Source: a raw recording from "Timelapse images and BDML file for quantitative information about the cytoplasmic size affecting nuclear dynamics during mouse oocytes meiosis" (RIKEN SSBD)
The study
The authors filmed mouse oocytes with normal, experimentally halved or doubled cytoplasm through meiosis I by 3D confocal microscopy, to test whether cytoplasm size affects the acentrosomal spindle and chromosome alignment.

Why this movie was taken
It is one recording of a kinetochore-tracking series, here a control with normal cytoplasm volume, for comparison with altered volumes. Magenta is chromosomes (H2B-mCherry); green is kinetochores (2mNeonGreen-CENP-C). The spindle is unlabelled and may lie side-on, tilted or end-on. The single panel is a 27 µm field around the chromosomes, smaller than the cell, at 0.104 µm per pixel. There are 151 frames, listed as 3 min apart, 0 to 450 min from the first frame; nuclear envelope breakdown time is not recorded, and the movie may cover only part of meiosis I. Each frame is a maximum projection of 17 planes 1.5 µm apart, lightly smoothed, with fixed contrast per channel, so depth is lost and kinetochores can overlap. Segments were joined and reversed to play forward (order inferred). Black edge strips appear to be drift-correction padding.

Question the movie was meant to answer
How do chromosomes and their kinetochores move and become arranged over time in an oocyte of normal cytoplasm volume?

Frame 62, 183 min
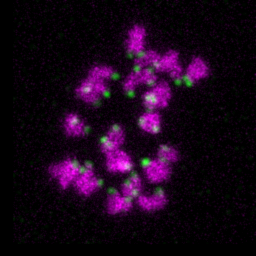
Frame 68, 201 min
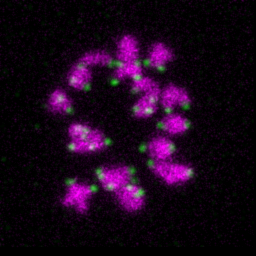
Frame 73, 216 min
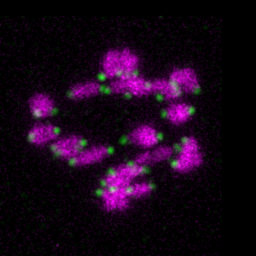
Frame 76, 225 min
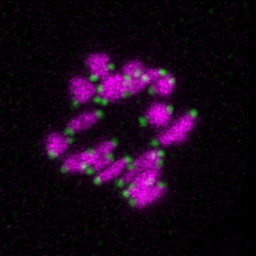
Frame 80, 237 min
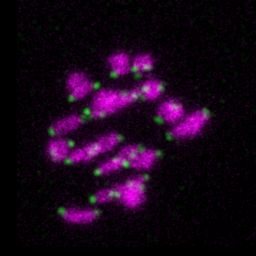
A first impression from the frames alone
The first shared stretch axis lies in the plane of the chromosome ring, not across it. At 201-216 min the bivalents form a ring around an almost empty centre, yet several on both sides have CENP-C foci end to end along one axis within that ring. In the usual mouse-oocyte model, a belt seen face-on has the spindle axis running through the hole. A full shell around the microtubule ball should also leave bivalents over the centre in a maximum projection. The bivalents therefore seem to lie mostly in a sheet or at the flanks containing the new axis. Inference: the bipolar axis may form within the belt plane, or the ball may be flattened. Bivalents would then start biorientation spread along the spindle, which could explain the long, dispersed phase that follows.

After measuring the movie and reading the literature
Chromosome pairs spread along the new spindle axis
In two of six mouse egg cells filmed, paired chromosomes spread out along a direction as they first stretched in it; in one this opened an empty ring, but flat projected images cannot show whether that ring was a sheet or a hollow ball.

The test that would decide this, three-dimensional positions with labelled poles, cannot be run: the movie is a maximum projection with an unlabelled spindle. Projection could turn a hollow ball into the ring, and it hides rotation.

What is seen is clear. About 200 min into this control movie, bivalents that had no common direction begin to stretch along one, around an open centre. At 207-213 min, pairs longer than 2 um share an axis (S 0.88-0.93, n = 10-13), unlike the testable frames at 117-177 min. With 37-40 of 40 foci visible, few bivalents can be missing.

A circular belt tilted towards the viewer is disfavoured. At 207-210 min the group is 1.30 times as extended along the axis as across it, and simulated belts match that together with the long pairs in at most 0.1% of draws. This rests on point estimates: the 95% interval is 0.90-1.94, the chromatin mask gives only 1.15, and a random sphere reaches 1.30 in 7.8%. The rise from 0.59 at 195 min is better supported (0.997 of bootstraps).

The inference that the axis forms within the belt, or that the ball is flattened, is not shown. Random spherical or elongated shells give so large a hole in 2-13% of draws, in the best of many frames, and a shell lacking about three polar bivalents would suffice.

The extent of the group rises steadily over five frames. Seven hand-tracked bivalents spread from 3.3 to 5.6 um s.d. between 198 and 207 min while their mean pair length along the axis hardly changed (2.93 to 2.82 um), against simple rotation. But individual pairs varied, median automatic pair length rose, and motion was fast enough for identity errors.

The spread accompanies stretch in 2 of 6 movies, this one and control L24. One halved oocyte stretches without it; the electrofusion control and the doubled oocyte are elongated beforehand; the other halved oocyte is untestable. Here the spread recurs at 276-351 min, so it is not one brief event.

The best account is early bipolarization with bivalents still dispersed along the axis. What drives the spread is untested. The nearest paper opened, PMC12457643, describes surface congression to a belt, then elongation and stretch. Only the spread at first stretch would be new, as a variant of that process in two controls. The source paper could not be read and may already report it.

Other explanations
(1) Axis forms inside a flat belt or flattened ball (first reader's inference): about 0.15. For: a shell without its extreme top and bottom caps gives hole 0.41, near the observed 0.38. Against: that omits only about 3 of 20 bivalents; random spheres give >=0.38 in 2-7% and in-plane prolate shells (1.3-1.5) in 5-13%, over many frames inspected; flatter sheets predict 0.49-0.59. At frames 65-66 the group was narrower along the coming axis (0.55-0.59; random sphere <=0.59 in 0.3%), but the axis was not significant then. Cannot be excluded: depth is lost.
(2) Rotation of a flat or elongated group into view: about 0.15. For: median automatic pair length rises with the spread, and motion is fast. Against: centres of seven tracked bivalents widen 1.7-fold with mean pair component 2.93 -> 2.82 um; compensating shortening or track errors could hide a rotation.
(3) Tilted belt: about 0.07. It fits frame 68 (40-60 deg) and is disfavoured at 70-71. Non-circular or broken belts were not modelled.
(4) Bivalents unseen in depth: about 0.03.
(5) Splice: under 0.05; segment joins are not recorded and cannot be checked, but ratios rise steadily over frames 66-70 (0.59, 0.65, 0.82, 1.03, 1.30), unlike one jump.
(6) Random unbiased shell with no spreading force: may account for the ratio in any one frame and overlaps the preferred reading.

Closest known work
PMC12457643 (opened in passages): nearest. A spherical spindle is sorted while chromosomes congress along its surface to the rim of the future equator (prometaphase belt, citing Kitajima 2011); the spindle then elongates and stretches bivalents. Same: stretch accompanies bipolarization of a sphere. Differs: it puts chromosomes at the equator first; spread along the axis at first stretch is not described in passages read. Left as possibly new: only the timing and direction of that spread, in 2 of 6 movies. PMC4501430 (opened in passages): control oocytes begin to congress into the belt about 2 h after NEBD; no ring-versus-axis geometry read. PMC12214816 (opened in passages): chromatin within 6 um of the equator, misaligned on MPS1 inhibition; no ring geometry read. PMC7253481 (opened in passages): slow kinetochore- and Prc1-dependent bipolarization. PMC11423871 (opened in passages): repulsion perpendicular to the axis in formed spindles. PMC3898714 (opened in passages): not relevant to this geometry. PMC11520954 and PMC5716262: unavailable, not read.

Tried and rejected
Needed but not possible: 3D positions with belt normal against pair axis, labelled poles, and segment-join positions. Structure-from-motion on five bivalents was inconclusive (rank-3 residual 0.37 um, rank-2 0.50). The regular, repelling shell, which excludes holes this large, was not kept as the only null because spacing need not be so regular. Pair statistics in the 53-um-field movies were set aside (45-84 detections per frame). My earlier claim that spread lasts about ten minutes and then reverses was withdrawn: the ratio falls to about 1 by frame 76 but is >=1.2 again at frames 93-118. My earlier count of about 3 of 5 repeats was narrowed, because elongation preceding stretch is not the same event. One script failed and was rerun.

